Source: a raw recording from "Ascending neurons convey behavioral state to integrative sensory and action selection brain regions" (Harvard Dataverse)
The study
The authors screen ascending neurons, which project from the fly's ventral nerve cord to the brain, by two-photon imaging of their axons while tethered adult female Drosophila behave on a spherical treadmill, spontaneously or after CO2 puffs.

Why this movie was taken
It is one of 50 driver lines, each labelling different neurons; the lines are not replicates or controls of each other. SS36118 split-Gal4 drives OpGCaMP6f (cyan, calcium) and tdTomato (red, activity-independent); whitish where both are bright. Top: one of six side cameras, fly facing right, scale unknown. Bottom: simultaneous cross-section of the neck connective, about 0.17 µm/pixel horizontally, vertical scale unknown. White outlines and magenta numbers (0-5) are burned-in axon ROI marks. 300 frames at 20 frames/s, 0-14.95 s (inferred); the two-photon image updates only about 4.3 times/s. CO2 puff from a needle in front of the fly at 4.6-6.7 s (±0.2 s). This is a noisy, compressed rendering, not dF/F, so calcium changes may be hidden; black or warped margins are probably padding or motion correction. The window was picked automatically from fluorescence traces.

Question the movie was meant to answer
Does the fluorescence of any marked axon change in relation to the fly's behavior or the puff, and if so, in which axons and when?

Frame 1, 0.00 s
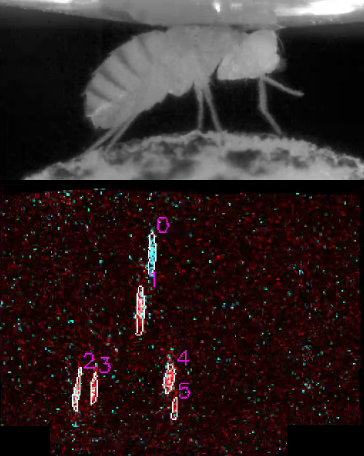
Ascending neurons have cell bodies in the ventral nerve cord, the fly's counterpart of a spinal cord, and send axons through the neck connective to the brain. In other work, such axons carry reports about walking, grooming, posture or leg contact, which the brain can use to interpret its sensory input and choose the next action. Here the connective is cut in optical cross-section, so each outlined spot is an axon running up toward the head. When an axon fires, calcium enters through voltage-gated channels and OpGCaMP6f brightens within tens to hundreds of milliseconds, then fades more slowly; tdTomato marks the same axons regardless of activity. The experiment asks whether any of the six follows spontaneous behavior or the CO2 puff, a stimulus that flies may avoid or approach (PMC10756536) and that can also bend the antennae mechanically (PMC9605690).

Before the puff, the tethered fly has its mid and hind legs on the ball and one foreleg held forward, off the surface; a single frame cannot say whether it is resting, stepping or reaching. Axon 0 is dominated by OpGCaMP6f, whereas axons 1, 3, 4 and 5 show mostly tdTomato and axon 2 is dim. Axon 0 may already be active, but it could simply express more indicator relative to tdTomato, so only changes over time will tell.

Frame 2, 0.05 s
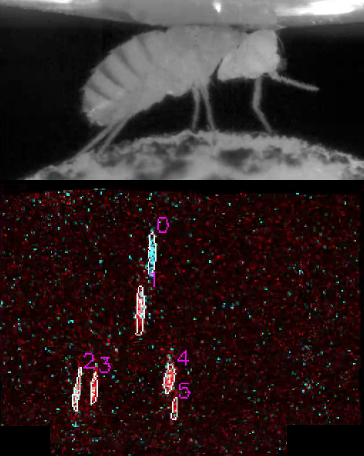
The fly is taking a forward step: the raised foreleg reaches further ahead in swing, while the other foreleg and the visible mid and hind legs stay on the ball and sweep backward. The ball turns tailward with the planted feet, by about 1.4 degrees in 50 ms, so these legs are probably pushing it in stance, rather than the fly only reaching with one foreleg. Two frames cannot show whether this is sustained walking or a single step.

In other work, this alternation comes from motor circuits in the ventral nerve cord, shaped by leg proprioceptors, and some ascending neurons relay walking state to the brain. Whether any of these axons does so cannot be judged yet, because the two-photon image has not refreshed. The unchanged OpGCaMP6f signal is thus not evidence that the axons ignored the step.

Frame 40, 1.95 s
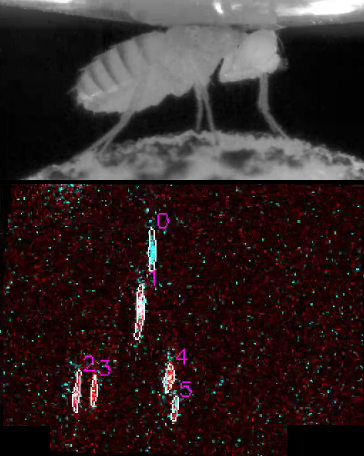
The fly ends its single forward step and settles into a quiet stance: by 0.35 s the reaching foreleg is down beside its partner, the abdomen has lifted and stretched backward, and this posture holds to 1.95 s. The ball stays where the step at 0.05 s left it instead of rolling back, so that step did propel the fly, but it was one step and not a walking bout. Motor neurons are probably now holding the legs in steady support, with the abdomen under separate postural control.

Axon 0 keeps its strong OpGCaMP6f signal through both movement and stance, so it shows no clear tie to the step; tonic activity or high indicator expression could explain it. Axon 5 becomes whiter from about 0.60 s and stays so over most updates, while its tdTomato holds nearly steady, a probable modest calcium rise during standing. Axons 1 and 4 whiten more slightly and less steadily. Axons 2 and 3 show no convincing change.

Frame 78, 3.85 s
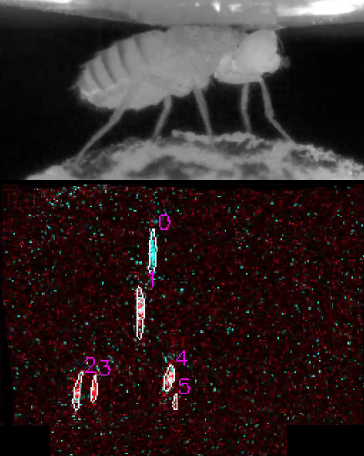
The fly leaves its quiet stance by turning on the spot, then walks forward, all before any CO2 arrives. It stands still to 2.25 s; from then to 2.60 s the near flank of the ball sweeps tailward while its top hardly moves, which means the fly rotates away from the camera, by roughly 29 degrees. Smaller turns follow, and from about 3.10 to 3.60 s the whole ball rolls tailward as fore, mid and hind legs alternate, so forward propulsion is added to the turning. Leg motor circuits are probably driving the two sides unequally at first and more evenly later. From 3.60 to 3.85 s the feet are planted apart and the ball rests, a pause.

Axon 0 stays rich in OpGCaMP6f from standing into stepping, which again favours tonic activity or high expression over a walking signal. Axons 5 and 4 turn back toward tdTomato at the first update after movement starts, at 2.45 s, and stay low through the bout. This supports the earlier hint that axon 5, and more weakly axon 4, carry more calcium while the fly stands, although the connective also shifts as it walks. Axons 1, 2 and 3 show no consistent rise, so a large walking-locked increase is unlikely in any axon.

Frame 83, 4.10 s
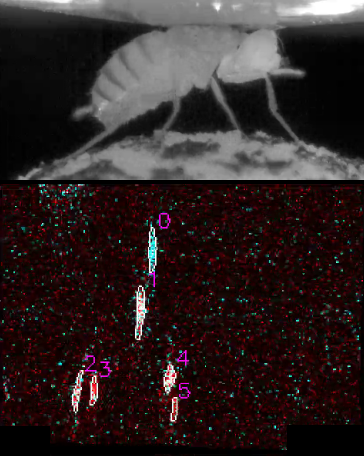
The fly makes a fast spontaneous turn, about half a second before the puff, after a short forward push. From 3.85 to 3.95 s the ball rolls slightly tailward under planted feet. One foreleg lifts at 3.95 s, reaches straight ahead at 4.00 s and is back on the ball by 4.05 s, and a foreleg is already extended again at 4.10 s. Between 4.00 and 4.10 s the near flank of the ball sweeps tailward much farther than its top, so the body rotates away from the camera by roughly 25 degrees in two frames, with little forward travel. A middle leg repositions, and by 4.10 s a hind leg, probably in swing, shows behind the abdomen. Leg motor circuits are probably stepping rapidly with unequal drive on the two sides, while the more steeply angled abdomen suggests a change in body posture.

Only the last frame brings a new two-photon image. Axon 1 looks somewhat whiter, a possible OpGCaMP6f rise, but one update during visible tissue shift cannot establish it. Axon 0 remains bright, and axons 2-5 show no convincing calcium change.

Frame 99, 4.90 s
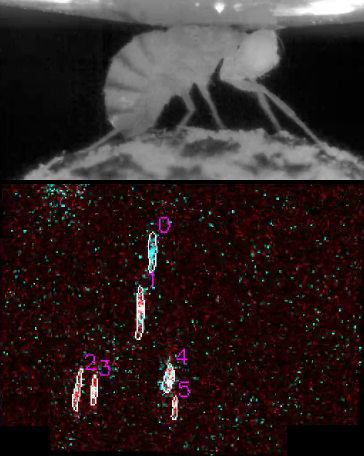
The fly turns partway back, holds still, and then starts to back up just as CO2 probably arrives. From 4.15 to 4.25 s, as the raised legs land, the ball rotates the other way, a small turn toward the camera of about 7 degrees with a slight backward component. The legs then hold nearly still to 4.75 s while the abdomen curls under, a posture change that starts before the puff. Between 4.85 and 4.90 s a middle foot shifts backward, the thorax tilts and the whole ball rolls headward, so the fly has begun a backward step, perhaps a retreat from the needle.

Axon 4 turns from mostly tdTomato to OpGCaMP6f-rich in the image shown from 4.80 s, the clearest sign of calcium entry so far. Axon 3, on the other side of the connective, also begins to whiten from 4.55-4.80 s. The rise thus appears with puff onset and is already displayed just before the first backward roll, although each scan takes about 0.23 s and puff timing is uncertain by 0.2 s, so the order is not secure. The abdominal curl came first without a rise, and the small backward component of the earlier turn was not followed by one. Axon 5 looks slightly paler; axons 0, 1 and 2 show no clear rise.

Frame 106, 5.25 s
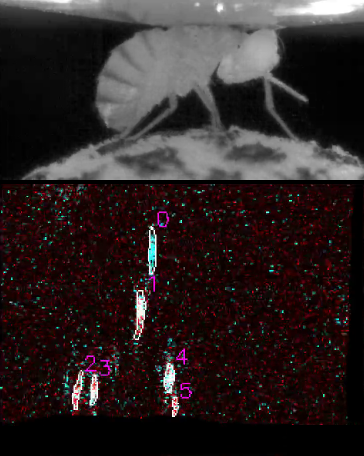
The fly is now walking backward with the CO2 on, which strengthens the earlier suspicion of a retreat. The ball surface under the body rolls toward the head in nearly every frame, about 8 degrees in 0.3 s, carrying the planted feet forward with it; a brief swing of the body away from the camera near 5.00 s masks part of it on the near flank. A foreleg lifts at 5.00 s and is set down nearer the body by 5.10 s. A hind leg reaches out behind the abdomen at 5.20 s and lands by 5.25 s, as a foreleg lifts again. Leg motor circuits are probably running the step cycle in reverse, pushing the ball forward in stance and swinging the legs rearward.

Axon 4 stays rich in OpGCaMP6f over two more two-photon updates, so its calcium rise now looks real rather than a single-update artefact. Axon 3 whitens strongly over the same updates, one step behind axon 4. Axons 0, 1 and 2 stay within their flicker, and axon 5 is hard to judge because the image margin cuts into it. Neither axon 3 nor axon 4 rose during forward stepping or turning, so backward walking or the puff itself fits better than walking in general; the two overlap here and cannot be separated.

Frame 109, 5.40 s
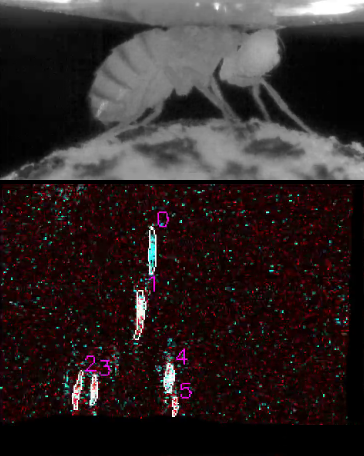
The fly continues its retreat with the CO2 still on, stepping backward through alternating swing and stance rather than one push. The foreleg raised at 5.25 s is down close to the body by 5.30 s, while a hind leg reaches out behind the abdomen and lands by 5.35 s. The ball hardly shifts while the foreleg comes down, but it is already rolling headward during the hind leg's swing and goes faster by 5.40 s, carrying the planted fore and middle feet forward. Leg motor circuits are therefore probably overlapping swing in some legs with a backward push by the others. The abdomen also extends rearward, partly undoing its earlier curl.

The two-photon image does not refresh over these 150 ms, so the unchanged OpGCaMP6f in axons 3 and 4 is not evidence of sustained calcium. Whether either axon follows this stroke must wait for the next update.

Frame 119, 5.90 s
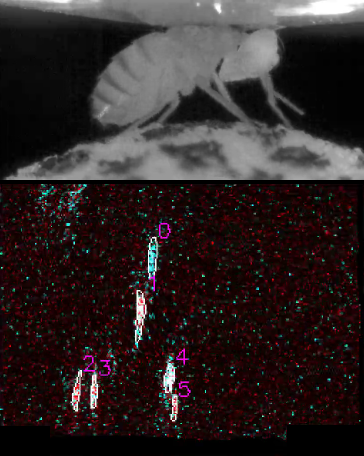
The fly pauses its retreat while the CO2 is still on, then takes another backward step. The ball rolls a little further toward the head by 5.50 s and then almost stops. All visible feet stay planted through 5.80 s, so leg motor circuits are probably holding a braced stance between bursts of stepping. By 5.90 s a foreleg has lifted, while the middle feet and the ball surface have moved headward again, a renewed push from the stance legs.

Axon 4 stays equally rich in OpGCaMP6f in two new two-photon updates, at 5.50 s and about 5.70 s. Axon 3 reaches its whitest at 5.50 s and is lower at 5.70 s, but still far above its level before the puff. Both signals thus outlast the stepping, which argues against following each stroke. The puff, a sustained retreat state or slow indicator decay could all explain this, and the pause is too short to choose. Axons 0, 1 and 2 show no convincing change, and axon 5 remains partly cut by the image margin. The 5.90 s step has no fresh calcium image yet.

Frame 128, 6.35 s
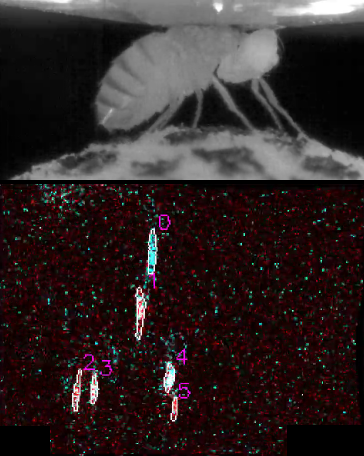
The fly stays in its stop-and-go retreat with CO2 on, holding a braced stance and then taking a faster backward step. The foreleg raised at 5.90 s is down by 6.00 s, and the feet stay planted through 6.20 s while the ball only creeps. By 6.30 s the ball has rolled headward, carrying planted feet forward as a foreleg and a leg under the thorax, probably a middle leg, swing; both land by 6.35 s. Leg motor circuits are probably unloading some legs while the others push. The abdomen draws in and points more steeply down.

Axon 4 remains rich in OpGCaMP6f in the updates at about 5.95 s and 6.20 s, now about 1.4 s after its rise. Axon 3 also holds well above its level before the puff in both. This favours sustained input from the puff or a retreat state, though repeated bursts with slow indicator decay could also maintain it. Axons 0, 1, 2 and 5 vary only within their earlier flicker. The latest step has no fresh calcium image.

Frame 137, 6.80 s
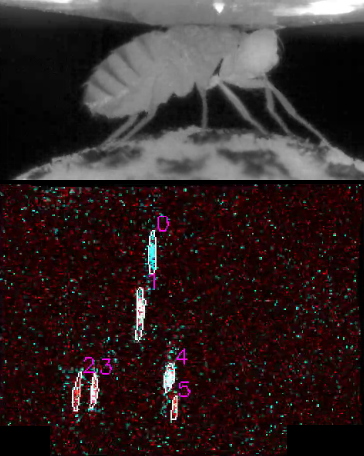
The fly keeps retreating as the puff reaches its end, with two backward strokes separated by a brief halt. One hind leg extends behind the abdomen from 6.40 s and is planted by 6.50 s, and the ball then rolls headward until 6.60 s. At 6.65 s the other hind leg and a middle leg are in the air together, and both are down by 6.70 s; the ball rolls headward again from then to 6.80 s, carrying the forefeet forward. Each stroke follows a rearward foot placement, probably because leg motor circuits push once enough legs are loaded. The abdomen rises and stretches rearward, undoing its downward curl.

Axon 4 stays rich in OpGCaMP6f at the 6.40 s and 6.65 s updates although the abdomen uncurls, so the curled posture alone is a poor explanation; the puff or a retreat state remain open. Axon 3 stays raised too. Axons 0, 1, 2 and 5 show no convincing calcium change. The last update falls near gas offset, so whether either axon outlasts the CO2 is still untested.

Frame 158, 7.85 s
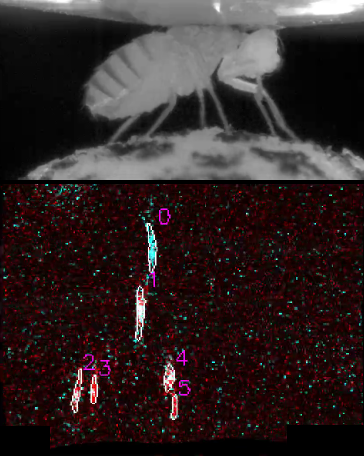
The fly's retreat ends after the CO2 stops, and it starts to turn on the spot instead. The ball rolls headward a little more to 6.90 s, rests, and makes the last backward stroke at 7.15-7.30 s, as a middle leg is reset beneath the thorax. At 7.55-7.70 s a middle leg swings and the near flank of the ball shifts headward much more than its top, so the fly rotates toward the camera by roughly 7 degrees without moving back. A foreleg lifts at 7.70 s and is down by 7.85 s. Leg motor circuits are probably losing their backward drive while unequal stepping on the two sides reorients the body.

Axon 3 falls steadily from 7.10 s and is back near its pre-puff level by 7.85 s. Axon 4 falls less smoothly: it pales in the update at 7.10 s, is OpGCaMP6f-rich again at 7.35 s, just after the last stroke, and shows more tdTomato by 7.80 s. Calcium thus drops over about a second as gas and retreat fade together, so the two remain inseparable; axon 4's brief recovery leans toward retreat but is near flicker. Axons 0, 1, 2 and 5 show no sustained change.

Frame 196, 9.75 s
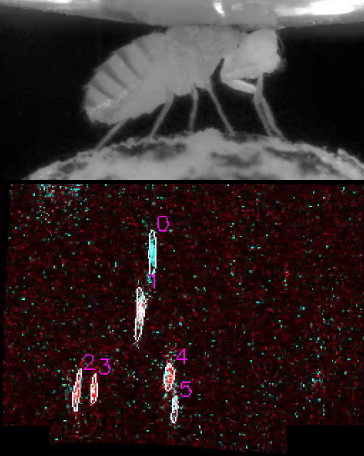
The fly makes one more turn on the spot and then stands still. At 7.90-8.05 s, as the leading foreleg is lifted and set back beside its partner, the near flank of the ball moves headward more than its top, a turn toward the camera of about 10 degrees with no backward travel. From 8.05 s the feet and ball stay fixed to 9.75 s, so leg motor circuits have probably switched from stepping to steady support.

Axon 4 is still rather pale at 8.05-8.30 s and then settles at a level well below that of the puff, about what it showed while standing at the start. With the gas off for seconds and the fly motionless, its calcium has fallen as CO2 and retreat ended, and the turn brought no clear new peak. Axon 3 is already largely tdTomato. Axon 5 becomes paler from about 8.30 s and stays so over most updates of the stance, while its tdTomato hardly changes, which repeats the modest rise seen in the first quiet stance. Axons 0, 1 and 2 show no clear calcium change.

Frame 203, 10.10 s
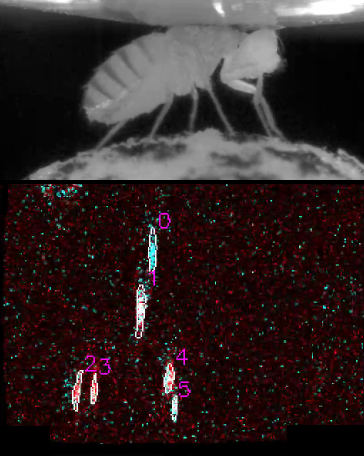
The fly holds its quiet stance: every visible foot stays planted and the ball does not turn through 10.10 s. Leg motor neurons are probably still giving steady postural support, with the backward stepping drive off.

The axons get only one new two-photon image in this stretch, at about 9.90 s, and none shows a clear calcium change in it. Axon 4 remains mostly tdTomato with pale edges, so its calcium stays well below the level seen during the puff and retreat while the fly stands in clean air. This fits a signal tied to the gas or to sustained retreat, rather than to standing braced on the ball. Axon 5 looks pale again, as at 9.75 s, which mildly supports a small rise during standing, although the connective has also shifted slightly. Axon 1 is still whitish, axon 0 OpGCaMP6f-rich, and axons 2 and 3 mainly tdTomato.

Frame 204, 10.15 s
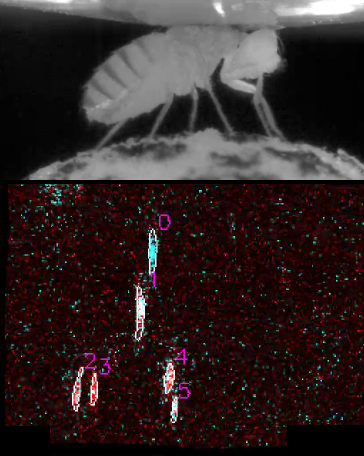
The fly stays in its quiet stance, with every visible foot planted and the ball still, so leg motor circuits are probably holding the same postural support. What is new is one two-photon update, which samples the axons while behavior is constant and so gives a sense of their flicker at rest.

Axon 5 is a little less pale than in the previous image, but still whiter than it was during stepping, so the small drop is within flicker and leaves its probable calcium rise during standing in place. Axon 4 remains mostly tdTomato with pale edges, about 3.4 s after the puff ended, with no sign of its earlier strong rise returning. Axons 2 and 3 are also mainly tdTomato, axon 1 is whitish and axon 0 stays OpGCaMP6f-rich, none changing beyond flicker.

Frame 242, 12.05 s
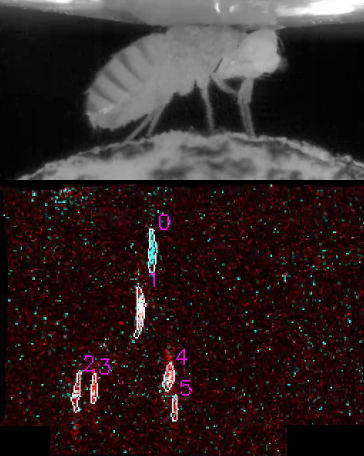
The fly ends its long quiet stance, first with a small turn and then by walking forward, about 5 s after the puff ended. Every visible foot stays planted to 11.10 s, and after that the ball creeps slightly tailward while a middle leg and a foreleg reposition. At 11.70-11.80 s the body turns toward the camera by about 6 degrees. From 11.80 to 12.05 s the whole ball rolls tailward by about 4 degrees, a foreleg reaches ahead and lands, the forefeet are carried back toward the thorax, and the rear legs regroup nearer the body. This is the reverse of the ball's motion during the retreat, so leg motor circuits are probably driving forward steps.

Axon 5 stays pale to about 11.30 s and then turns toward tdTomato over the updates from 11.55 s, as the fly starts to move. Axon 4 also loses its slight paleness. This fits both axons carrying somewhat more calcium during standing, though the connective shifts from about 11.40 s. Axon 3 stays mainly tdTomato. Movement alone therefore does not bring back the rise of axons 3 and 4, which weakens a general locomotion signal and leaves the puff or sustained retreat. Axons 0, 1 and 2 show no convincing response.

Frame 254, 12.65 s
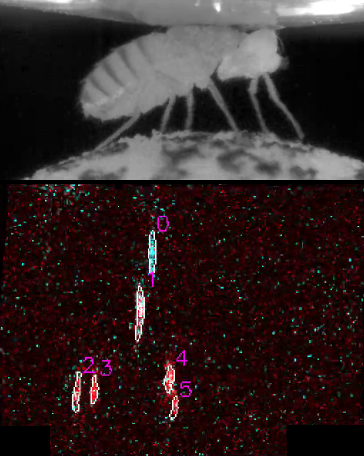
The fly keeps walking and turns as it does so. By 12.15 s one foreleg is reaching ahead in swing and a middle leg has moved up toward the forefeet. The foreleg is down by 12.25 s and a foreleg reaches further by 12.35 s. From 12.10 to 12.60 s the near flank of the ball drifts headward while its top moves tailward, most clearly after 12.35 s. The fly is therefore rotating toward the camera, by roughly 24 degrees in all, while still stepping forward by about 5 degrees of ball rotation. At 12.60-12.65 s the turn stops and the whole ball jerks tailward, a strong forward push, as a rear leg is brought under the thorax and the abdomen rises and stretches back. Leg motor circuits are probably driving the two sides unequally during the curve and together in the final push.

Axon 4 stays mainly tdTomato in the updates at 12.25 and 12.50 s, as it did in the forward stepping and turning before the puff. Active stepping in a curve therefore does not revive its calcium rise, which further supports the puff or sustained retreat. Axons 3 and 5 also remain mostly tdTomato. Axon 0 dims somewhat at 12.50 s, but the connective shifts at that update, so this is not a secure calcium fall. Axons 1 and 2 show no rise.

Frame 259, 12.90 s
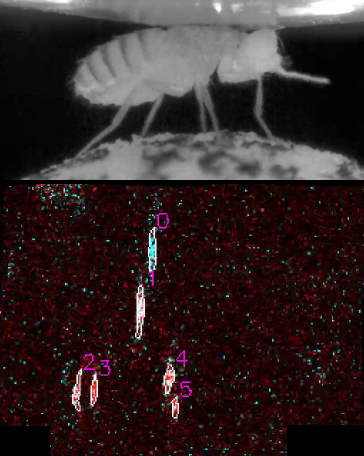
The fly completes its forward push: the strong tailward roll of the ball that began just before 12.65 s carries on to 12.80 s while fading. A foreleg lifts by 12.70 s and comes down through 12.75 s, while a middle leg leaves the ball, swings under the thorax and lands beside its partner by 12.80 s, and the planted feet are carried back. The ball then nearly stops as a foreleg lifts again at 12.85 s and reaches straight ahead at 12.90 s. Leg motor circuits are probably overlapping swing in some legs with a stance push in the others.

The only new two-photon image, at 12.70 s, falls during this push, so it may catch only the start of any response. In it axon 4 remains mostly tdTomato, with no return of its puff-period rise, and axons 3 and 5 are mostly tdTomato as well. Axons 0, 1 and 2 show no convincing calcium change.

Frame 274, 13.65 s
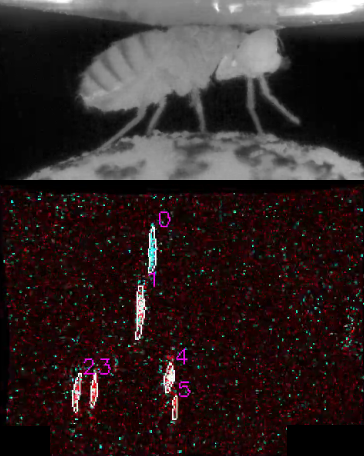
The fly steps backward briefly without renewed gas, about 6.5 s after the puff ended, and then turns. The foreleg reaching ahead at 12.90 s is down by 13.00 s, and a small tailward roll at 13.05-13.15 s gives one last forward push. From 13.15 to 13.30 s the ball rolls headward by about 3 degrees as a foreleg swings under the head, carrying the middle feet forward, and it creeps on to 13.50 s. That is far less than the retreat during the puff. From 13.50 to 13.65 s, with a foreleg raised, mainly the near flank of the ball moves headward, so this later motion is a turn toward the camera of about 7 degrees rather than a larger backward stroke. Leg motor circuits have probably switched from forward to backward drive and then to turning.

Axon 4 is mostly tdTomato in the 13.40 s update, right after the main backward roll, then turns somewhat whiter at 13.65 s, when the fly is turning. That level is no higher than during quiet standing, it is one update with tissue shift, and axon 3 does not rise with it. This is weak evidence for a backward-walking signal. Axons 0, 1, 2 and 5 show no sustained change.

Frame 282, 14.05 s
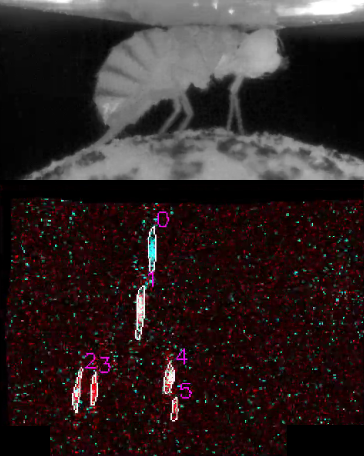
The fly finishes its turn and ends with a forward push, curling its abdomen under as it does so. The leading foreleg lands by 13.70 s and is set back beside its partner by 13.80 s, as another leg, probably a middle leg, swings forward under the thorax. From 13.65 to 13.85 s the near flank of the ball moves headward while its top moves tailward overall, so the body rotates a further 15 degrees or so toward the camera and advances slightly. From 13.85 to 13.95 s the whole ball rolls tailward under planted feet, carrying the fore and middle feet back, and then nearly stops. Leg motor circuits are probably driving one shared stance push, though a forward body shift fits too.

Axon 4 is a little whiter than in the earlier stepping in the one new update at 13.90 s, but less than at 13.65 s. Since it stays no higher than during quiet standing, and since turning and forward motion have followed the short backward step, it cannot be tied securely to backward walking. The slight whitening was already present before the strong abdominal curl. Axon 3 stays mainly tdTomato, and axons 0, 1, 2 and 5 show no clear change.

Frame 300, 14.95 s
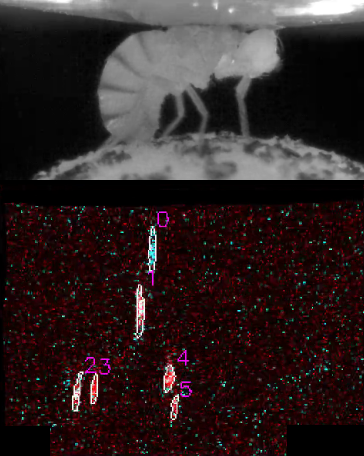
The fly makes one last small movement, mostly a turn on the spot, and then stands still with its abdomen curled under. At 14.10-14.20 s the near flank of the ball moves headward more than its top, a turn toward the camera of about 9 degrees with a slight backward component, as a middle foot shifts forward and the forefeet line up beneath the head. The ball and visible feet then barely move, so leg motor circuits have probably returned to postural support.

Axon 4 is mostly tdTomato again from 14.10-14.35 s to 14.95 s. Neither the curled abdomen nor this small movement raises its calcium. Axon 5 shows no rise in this short stance, unlike the two longer ones, so its link to standing is not automatic. Axon 0 dims late, close to earlier flicker; axons 1, 2 and 3 show no clear change.

Over the movie, axons 3 and 4 have the clearest responses, both sustained through CO2 and retreat. The gas-free backward step near 13.2 s brought no rise in axon 3 and at most a marginal one in axon 4, so a brief backward step is not sufficient; the puff itself or a sustained retreat state fits better, and the two cannot be separated here.

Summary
Ascending neurons carry signals from ventral nerve cord circuits to the brain; OpGCaMP6f reports their calcium and tdTomato marks the axons regardless of activity. The fly alternated quiet stance (0.35-2.25 and 8.05-11.1 s) with turning and forward stepping, including a turn of about 29 degrees at 2.25-2.60 s and a fast one at 4.0-4.1 s. Near CO2 onset, from 4.85 s, it began to retreat, with leg circuits producing intermittent backward strokes until 7.30 s; the movements at 7.55-7.70 and 7.90-8.05 s were turns on the spot. Axon 4 turned OpGCaMP6f-rich in the image shown from 4.80 s, and axon 3 followed over the next updates. Both stayed high to about 6.9 s. Axon 3 was back near its starting level by about 7.8 s, axon 4 by about 8.5 s. Neither rose in forward stepping or turning. A brief gas-free backward step at 13.15-13.5 s brought no rise in axon 3 and only a marginal one in axon 4. Calcium thus probably followed the CO2 or retreat episode, outlasting single strokes, partly through slow indicator decay.

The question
This movie answers partly. Axons 3 and 4 clearly change, by similar amounts: compare 4.10 s with 5.40 and 6.80 s, then 12.05 and 14.95 s. Axon 5 shows a smaller change of another kind. It is paler during both long stances, for example at 1.75 and 10.10 s, and returns to tdTomato when the fly moves, at 2.55 and 12.35 s, while its tdTomato stays nearly constant; axon 4 does this more weakly. Axon 1 fluctuates without a reliable tie to behavior; axons 0 and 2 show no convincing response, though small ones could be hidden. CO2 and retreat overlap, so the main response cannot be assigned to either. The rise is already displayed at 4.80 s, just before the first backward roll, and the later backward step hardly reproduces it, which leans toward the puff or a sustained retreat state, but scan timing and a single event leave this open.

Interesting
Axons 3 and 4 lie on opposite sides of the connective and rise together, axon 4 one update earlier and with a slower, less even fall. They could be a left-right pair carrying a shared signal; the pairing is a guess. The similar size is fairly sure, the difference in timing less so. Comparing dF/F over many puffs, with the needle moved to either side, would test it.

Both stay OpGCaMP6f-rich through pauses between backward strokes (5.50-6.20 s). They could carry a retreat state, or the gas or touch of the puff, since puffs also bend the antennae (PMC9605690), rather than leg timing. In other work, activating moonwalker ascending neurons together with descending ones prolongs backward walking, although the natural activity of the dorsal pair goes with pushing the legs down (PMC6197219). Confidence is moderate for persistence, low for its meaning. Optogenetically evoked backward walking without gas, air puffs without CO2, and silencing these neurons would separate the possibilities.

Axon 5 may report quiet standing, opposite in sense to a walking signal. It rose in both long stances but not in the short ones with a curled abdomen (4.25-4.75 and 14.2-14.95 s), so stance length or abdominal posture may matter. Confidence is moderate for the change, low for its cause, and tissue shift during walking could contribute. Recording many rest bouts together with abdomen posture would test it.

Axon 0 stays OpGCaMP6f-rich across standing, stepping and puff. It may fire tonically, or carry more indicator relative to tdTomato. The constancy is fairly sure, its cause unknown. Blocking its spiking, or recording it electrically, would distinguish these.

